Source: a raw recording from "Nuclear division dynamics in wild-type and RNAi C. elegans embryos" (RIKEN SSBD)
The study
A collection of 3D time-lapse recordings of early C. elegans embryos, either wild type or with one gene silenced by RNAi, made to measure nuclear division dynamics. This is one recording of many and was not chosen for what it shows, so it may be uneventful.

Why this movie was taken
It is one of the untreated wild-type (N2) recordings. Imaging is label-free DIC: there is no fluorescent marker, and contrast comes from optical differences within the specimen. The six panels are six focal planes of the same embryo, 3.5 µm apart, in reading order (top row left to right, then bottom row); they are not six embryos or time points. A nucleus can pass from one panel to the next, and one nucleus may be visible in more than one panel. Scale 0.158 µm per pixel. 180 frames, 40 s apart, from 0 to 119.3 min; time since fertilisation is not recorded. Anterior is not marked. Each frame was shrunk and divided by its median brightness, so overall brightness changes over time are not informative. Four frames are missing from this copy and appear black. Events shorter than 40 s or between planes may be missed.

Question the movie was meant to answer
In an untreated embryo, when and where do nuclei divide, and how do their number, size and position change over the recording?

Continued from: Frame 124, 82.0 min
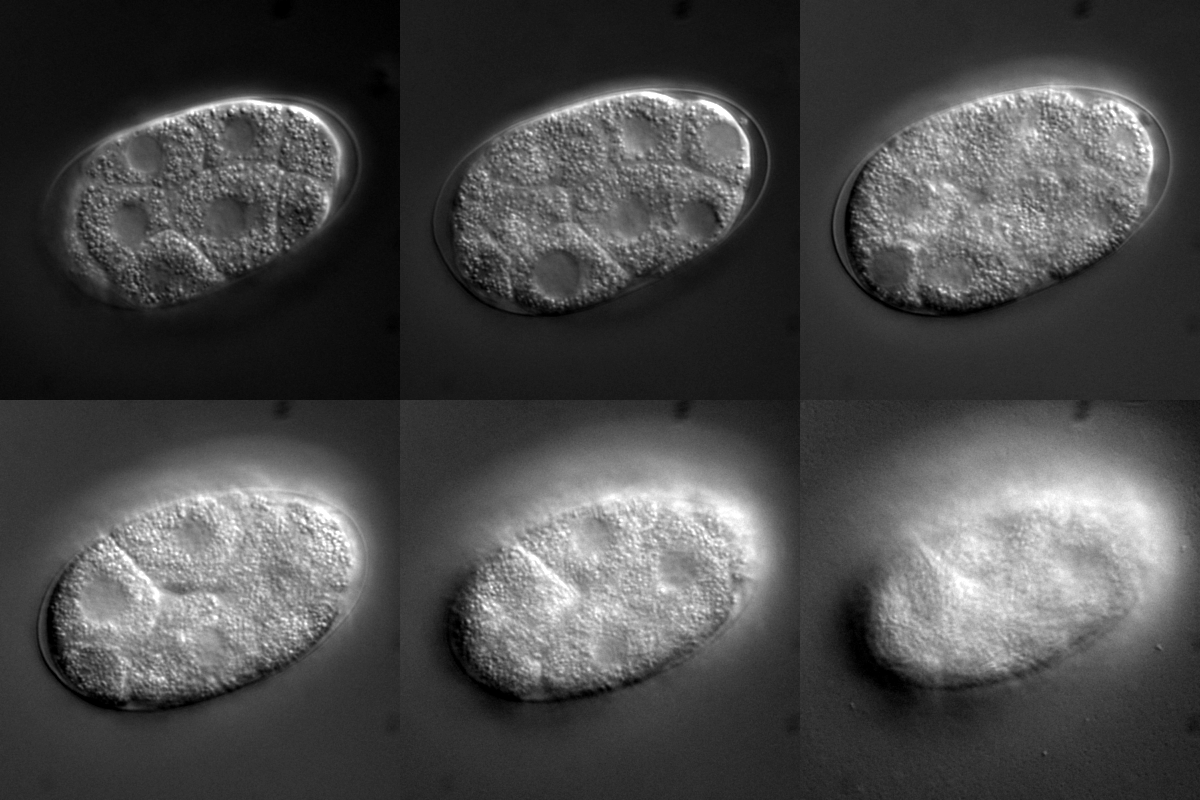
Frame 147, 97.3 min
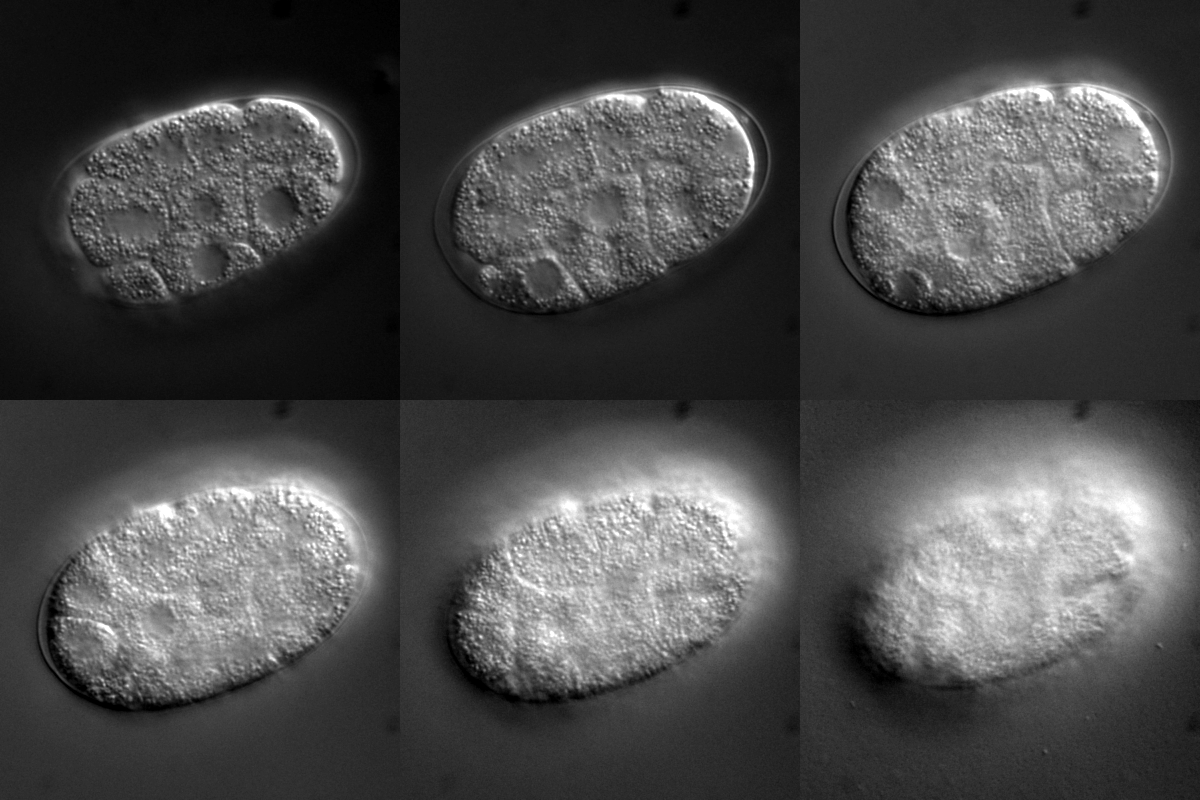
The embryo has passed from 12 cells to 16, and its AB cells are now dividing again toward a 24-cell stage. MS goes first: its nucleus is lost between about 83 and 84.6 min and a boundary divides it by 86.0 min. E's nucleus is stretched and blurred at 84.6 min, and by 87.3 min a boundary splits E crosswise into Ea and Ep, each with a nucleus by about 88 min. C keeps its nucleus until about 88 min and is divided by 90.7 min.

P3, the germline cell, follows. Its nucleus, beside Ep's, gives way to an oblique granule-poor spindle zone in the fourth plane at 94.0 to 94.6 min. By 95.3 min a boundary separates a small cell next to Ep, probably the new germline cell P4, from a larger, deeper one, probably D, and by 97.3 min each has a nucleus. The four lineages thus divide in the order MS, E, C, P3, while AB's descendants start another cycle.

Most AB nuclei remain round until about 94 min, then vanish by 97.3 min as notches cut the dorsal and anterior surfaces; one shallow posterior nucleus is still visible but elongated. About 20 minutes separate this round from the last, after earlier intervals near 16 and 17, so the AB cycle is lengthening.

Ea and Ep remain superficial; in other embryos gastrulation begins at the 26-cell stage, when they internalise (PMC3583717).

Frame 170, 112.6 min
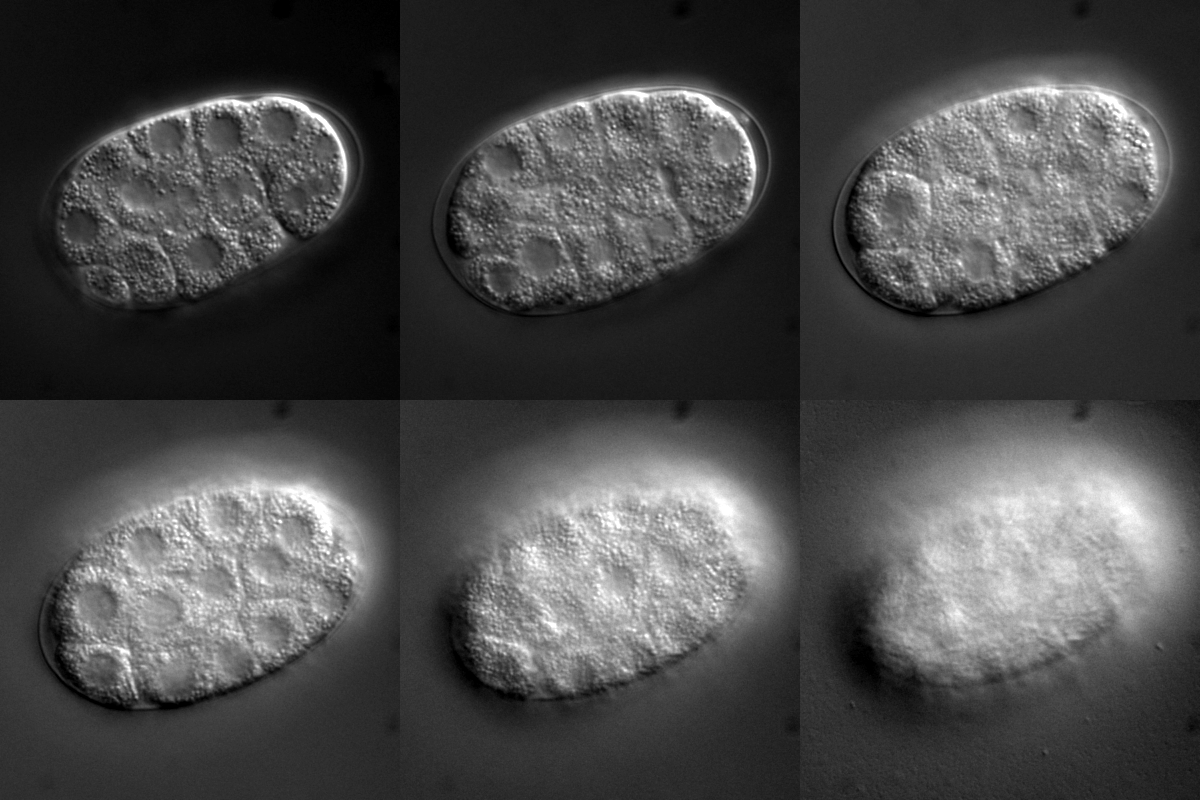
The AB lineage has completed another round and entered interphase, giving sixteen AB cells and an embryo of 24, and the MS daughters are now dividing. Discs missing from the fourth plane at 97.3 min reappear at 100.0 to 102.6 min and sharpen into about eight or more nuclei, while three line the dorsal side of the first plane. They are mostly about 5 µm across, smaller than earlier AB nuclei, as expected when cleavage partitions the cytoplasm without growth. The dorsal notches smooth as the daughters probably relax and adhere.

Two large shallow nuclei, one central and one anterior-ventral, probably MSp's and MSa's, persist to about 108 min but are lost or replaced by granule-poor patches by 111.3 min. A cleft then opens on the anterior-ventral flank and deepens by 112.6 min, so MSa at least is in cytokinesis. Most AB nuclei stay intact.

P3's two daughters keep separate nuclei through this interval: probably P4's small cell in the second plane beside Ep, and D's in the fourth. Ea's nucleus lies in the first two planes near the ventral edge, so ingression is not yet established.

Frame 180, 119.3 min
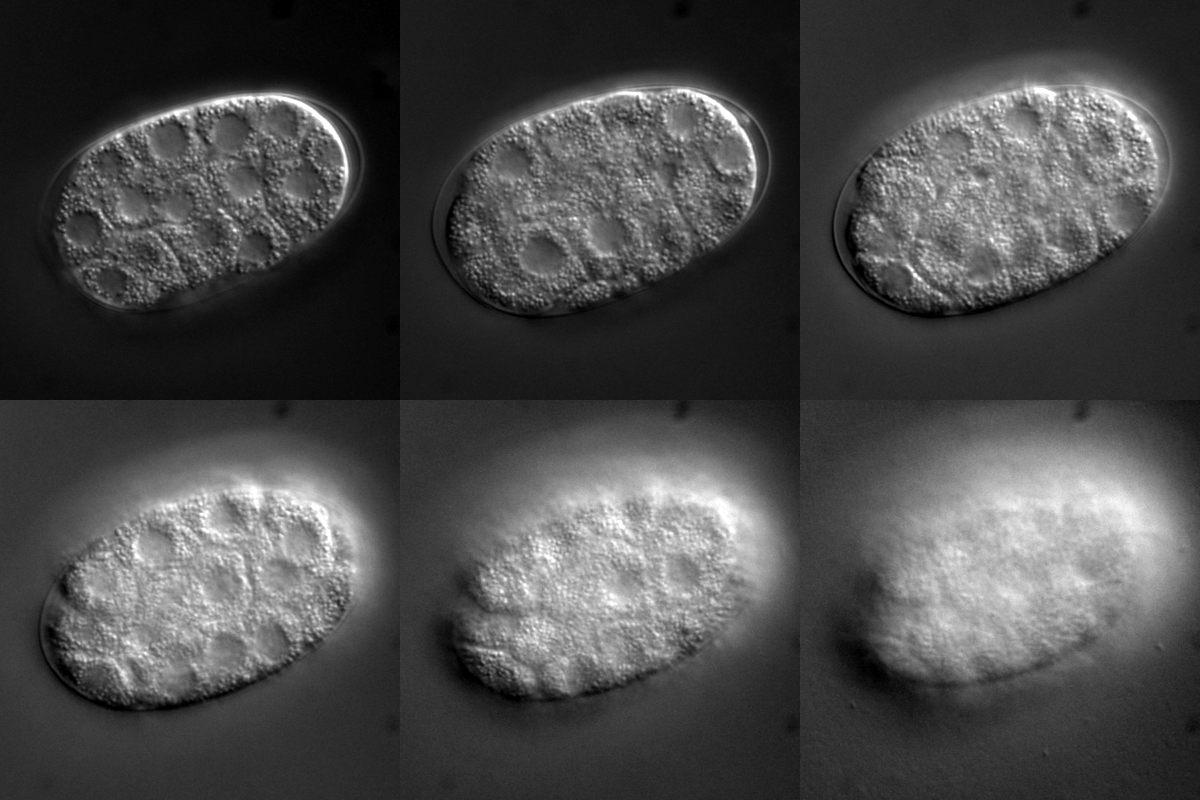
The MS daughters have now divided, and an E daughter may be starting to ingress as the recording ends. Round nuclei re-form on either side of the anterior-ventral cleft by about 114 min and persist in the first plane as the cleft relaxes, confirming the earlier reading of MS mitosis and taking the embryo to about 26 cells.

Just posterior to them, a nucleus probably belonging to Ea shifts about 3 µm inward from the ventral edge and becomes sharper in the second plane than the first by about 115 min. The probable Ep nucleus stays large in the second plane. In other embryos, Ea and Ep begin to internalise at the 26-cell stage, as neighbouring mesodermal cells leave mitosis: myosin gathers on their exposed surfaces and MS descendants extend over them (PMC3583717). The timing fits, but displacement by the dividing MS cells could also explain this small shift, and no covering extension is resolved.

The large posterior nuclei in the third and fourth planes, probably those of C's daughters, fade around 116.0 to 118.0 min, most clearly the more posterior one, and a posterior notch appears in the fifth plane by 119.3 min: probably mitosis and early cytokinesis. Most AB nuclei remain intact. P3's presumed daughters, D and P4, have not divided, leaving roughly 26 to 28 cells.

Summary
The embryo divides without growing, partitioning its cytoplasm into cells with different fates and cycle lengths. The zygote formed pronuclei by 7.3 min, ruffled and made a transient pseudocleavage furrow, then brought its pronuclei together posteriorly by 15.3 min; the pair turned and centred by about 19 min. It cleaved unequally from about 25 min into AB and P1. AB furrowed at 42.7 min and P1 by 44.7 min; AB's skewing division helped produce the four-cell rhombus by 48 min. ABa and ABp furrowed near 59 min, followed by EMS (64.6) and P2 (66.6), reaching eight cells by 68 min. Further AB rounds came near 76 and 97 min; MS divided by 86, E by 87.3, C by 90.7 and P3 by 95.3 min. MS daughters divided near 112 min, leaving roughly 26 to 28 cells. In other embryos, PAR polarity, unequal inheritance of mitotic regulators and P2's signals generate such asymmetries. Here they are inferred, since DIC shows only nuclei, boundaries and granules.

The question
Mostly answered. Through about 16 cells, division times and positions are clear to within a few minutes: one nucleus per cell at 28 min, four by 51.3, six by 62.0, eight by 71.3 and twelve by 82.0; sixteen cells by 95.3 min. AB nuclei divide first and nearly together; EMS and P2 lag, then MS, E, C and P3 follow in that order. Interphase nuclei swell to 6 to 9 µm early, but later AB nuclei are only about 5 µm. Positions change markedly: pronuclei meet posteriorly and centre, P2's nucleus moves about 8 µm dorsally (51.3 to 56.0 min), and nuclei shift between planes. After about 97 min, overlapping nuclei, 3.5 µm spacing and deep blur make counts and identities approximate.

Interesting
1. AB cycles lengthen and lineages drift apart. AB furrows are separated by about 16, 17 and 20 min, and the posterior lag grows from about 2 min (P1) to 7 or 8 min (P2). Rising nuclear content relative to cytoplasm or checkpoint activity could contribute. I am fairly sure of the trend, not the cause. Compare many wild types with *chk-1* RNAi or altered ploidy, using histone-GFP.

2. ABa and ABp divide with the same skew (59.3 min), while EMS and P2 nuclei move oppositely in depth. Chiral cortical flow drives this skew in other embryos and changes with Rho signalling (PMC4269833), but rolling or compression might contribute here; confidence is moderate. Image NMY-2 and membranes in uncompressed embryos, perturbing RhoA signalling.

3. Probable E-daughter nuclei, especially Ep's, look slightly larger than most AB nuclei at 119.3 min, and Ea's has shifted inward about 3 µm just after the MS daughters divided. Longer interphase or larger cell volume could explain size; early ingression could explain movement. Confidence is moderate for identity and low for ingression. Trace an *end-1* or *end-3* reporter with membrane and myosin markers.

